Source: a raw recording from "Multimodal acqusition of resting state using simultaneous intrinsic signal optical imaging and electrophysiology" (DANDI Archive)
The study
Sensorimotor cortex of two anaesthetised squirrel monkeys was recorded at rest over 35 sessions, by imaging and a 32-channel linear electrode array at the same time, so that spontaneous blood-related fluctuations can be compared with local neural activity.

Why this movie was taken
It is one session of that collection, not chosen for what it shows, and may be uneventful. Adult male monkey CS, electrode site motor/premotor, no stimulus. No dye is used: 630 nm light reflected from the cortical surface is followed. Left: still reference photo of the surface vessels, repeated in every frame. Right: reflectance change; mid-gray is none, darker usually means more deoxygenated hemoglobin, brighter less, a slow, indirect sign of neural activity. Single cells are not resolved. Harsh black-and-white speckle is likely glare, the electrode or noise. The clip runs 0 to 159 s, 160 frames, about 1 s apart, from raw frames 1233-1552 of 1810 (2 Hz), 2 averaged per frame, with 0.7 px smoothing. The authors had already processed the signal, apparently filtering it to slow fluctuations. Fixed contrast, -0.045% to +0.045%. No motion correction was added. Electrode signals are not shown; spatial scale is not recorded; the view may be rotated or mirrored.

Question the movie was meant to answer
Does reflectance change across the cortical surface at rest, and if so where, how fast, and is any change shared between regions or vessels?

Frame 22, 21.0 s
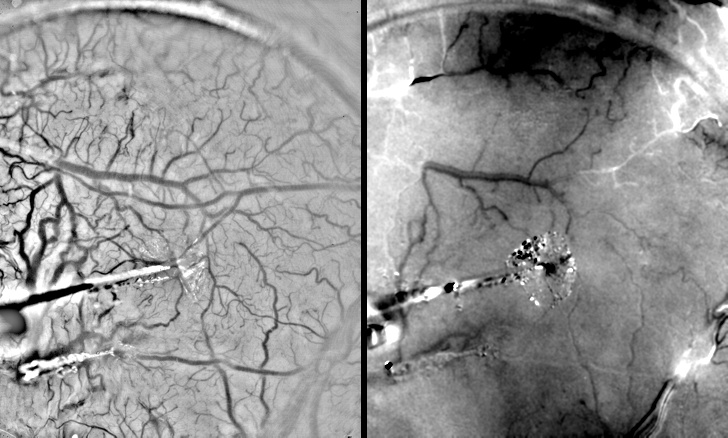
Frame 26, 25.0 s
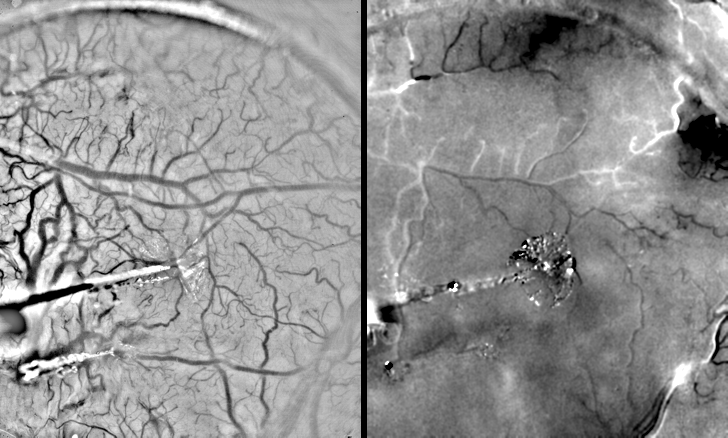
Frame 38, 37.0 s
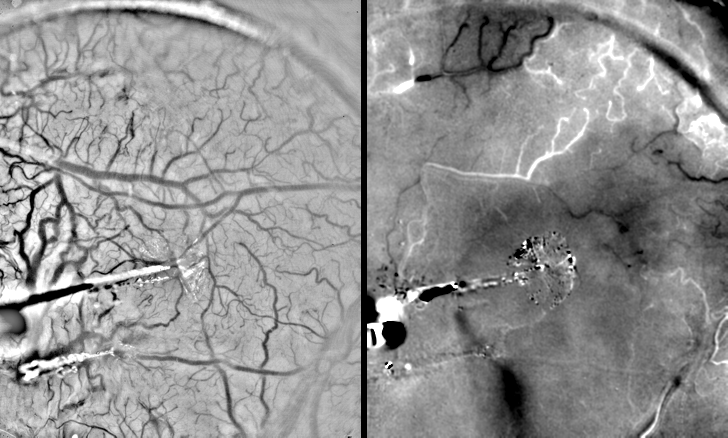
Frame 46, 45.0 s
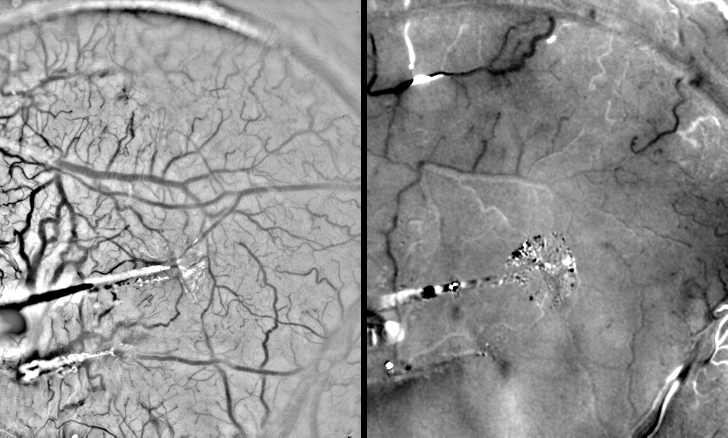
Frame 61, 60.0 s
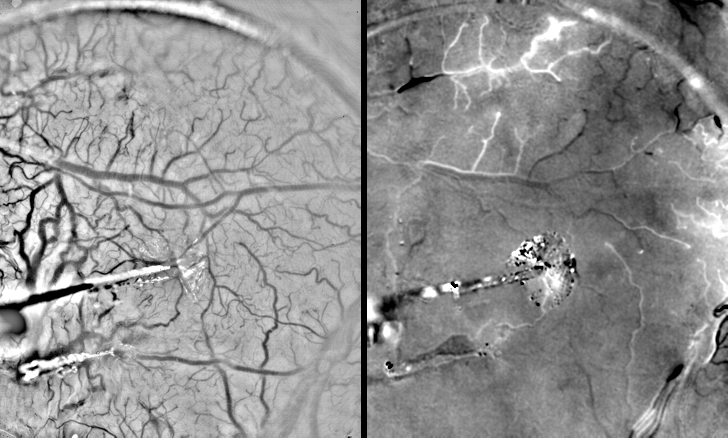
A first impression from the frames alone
Patch-to-trunk branch acts as a connected vein only at times, so its flow may switch or stall. Seen: brightness is continuous from patch to trunk at 21-27 s. The notes report darkness, then brightness, entering the branch from the patch end at 151-154 s. At other times the trunk-side stub and the hooked vessel behave as separate units: the stub is dark and ends abruptly while the patch vessels differ (100-104 s), the stub is bright and ends at a point (125 s), and the hooked vessel is bright to a blunt hook (131-133 s). The notes also report darkening from both ends at 140-142 s and loss of patch blood before it reached the trunk at 156 s. Known: cerebral veins lack valves and pial veins can anastomose, so direction can depend on small pressure differences. Inference: the branch could be a bridging vein between two drainage basins, carrying patch blood to the trunk in some cycles and toward the rim in others. A vessel segment that dips below the surface, or two tributaries meeting end to end, could look the same.

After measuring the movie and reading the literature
A brain-surface vein linking two drainage areas
A thin, unbroken surface vein in one monkey's cortex joins two drainage areas, and the blood-colour signals on its two sides matched in one recording but were often opposite in two others; a change in flow direction was not shown.

The switching idea first: it failed the test it needs. If blood mixes where the hooked rootlet joins, a fixed outlet forbids certain colour combinations. In this movie only 3 of 61 usable frames break the best fixed rule, fewer than in nearly all shuffled traces, so a steady, mostly rimward outlet fits. In rec_16217855, 15 of 41 break it, but 21% of shuffled traces do as well. Flow itself cannot be measured here.

What remains is a vein linking two basins. The still photograph shows an unbroken line from patch to fork, thinnest over about 23 pixels between two rootlets, and the same vessel appears in two other recordings of this monkey. The abrupt ends the first reader saw lie at rootlet junctions, where differently coloured blood meets: neighbouring points correlate above 0.9 along the limb but near zero at the hook.

The listed episodes are partly right. Continuous brightness at frames 21-27 is real, although the second rootlet is a strong local source. The dark stub, bright stub and blunt bright hook are there. Darkening from both ends is not seen in the bridge, and at frames 151-157 brightness fills only the limb.

Agreement between the two sides depends on the recording. They are opposite in 38 of 78 strong frames here, 46 of 56 in rec_16217855 and 0 of 85 in rec_16217853. In rec_16217855 the hook visibly shares colour with the bridge at some times and the limb at others, which keeps reversal possible, no more.

Processing could have contributed. The authors' filter makes signals oscillate about zero, so 'opposite' means opposite departures from a local average. Subtracting flanking tissue sharpens the step: without it the sides correlate at 0.76, 0.52 and 0.86 and alternation nearly vanishes. Two-frame averaging hides transit faster than a second, and a 160-second excerpt holds few cycles. Neither would draw the continuous vessel or place a sign change at the same junction. The proposed slope test gives both signs on the limb but also on control veins.

The seen part is anatomy and colour coupling in one vessel of one monkey, in three recordings. Direction, cause and the reason recordings differ are untested. The nearest opened paper, PMC12715225, describes vasomotion waves with deoxyhaemoglobin aligned to veins, not a venous link. Ten searches found no report of spontaneous switching; venous anastomosis itself is established knowledge. Speckle or Doppler imaging of this junction would decide it.

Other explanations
1. Fixed drainage divide near the junction or second rootlet, with basins oscillating at different phases. For: main, 3 of 61 rule-breaking frames, below the null; hook matches limb 22:3; low bridge amplitude. Against: in rec_16217855 the bridge has a strong signal often opposite to the limb beside the junction, and rec_16217853 shows one continuous colour. About 0.55 within each recording; it can coexist with a patent link.

2. Flank subtraction and regional phase waves make or enlarge the apparent step. For: raw r across the junction is 0.76, 0.52 and 0.86 in the three movies, and raw counts almost vanish. Against: sign changes along the vessel are visible in unsubtracted frames. About 0.2 as the main cause.

3. Buried vessel or two unconnected tributaries. Against: continuous line in 3 photos; bridge joins the stub (r 0.70, rec_16217855) or limb (r 0.96, rec_16217853). Depth was not imaged. Under 0.1.

4. Movement. Odd (edge-like) profile fraction is 0.11, 0.29 and 0.36 at the main hook, limb and bridge, and 0.19-0.20 in rec_16217855. The main bridge may be partly affected. Under 0.1.

5. Volume or calibre change: inseparable at one wavelength.

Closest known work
Nearest opened: PMC12715225 (passages), vasomotion in anaesthetised rats by optical imaging with electrodes. Same: slow spontaneous waves, with deoxyhaemoglobin aligned to draining veins. Differs: arterial origin; no venous link in the passages read. Left as new: a single pial link in a primate whose two sides agree or disagree by recording.
PMC4332216 (opened, passages): neonatal mouse pial venous plexus and flow-related remodelling over days. Same: interconnected pial veins. Differs: development, no second-scale change in the passages read.
PMC5622169 (abstract only): flow oscillations in rat pial arterioles and venules; no direction or anastomosis.
PMC12159494 (abstract only): travelling haemodynamic waves in inflamed rat cortex; not single veins.
From memory, untested: reversed flow in connected vessels after venule occlusion; a check did not find it.

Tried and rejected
Switch against null: rec_16217855 not significant (21% of nulls); main below null (1%).
Raw traces at the hook: 9 versus 0 frames in main, 0 versus 3 in rec_16217855. The fork in rec_16217855 itself gives 3 versus 2 in raw traces, so controls are not perfectly clean. Control junction frames against the presumed trunkward outlet: 0 in main; in rec_16217855 up to 4 of 29 at the fork and 2 of 45 at the lower vein.
When the two limbs differ in sign the hook must match one of them, so the split alone is not evidence.
Hook-limb versus hook-bridge correlation difference in main: p 0.10; in rec_16217855 p 0.89; in rec_16217853 p 0.51.
Second rootlet in main: matches bridge against stub 20 frames versus 1 the other way at threshold 0.25, 8 versus 0 at 0.5; no alternation.
Slope as direction: both signs on the main limb (3 versus 6 strong windows; raw 4 versus 6), but also on control veins such as 'sq' (2 versus 5) and 'patchlower' (3 versus 3).
Stub and trunk of rec_16217853 lie under an electrode-like artefact and were not used.

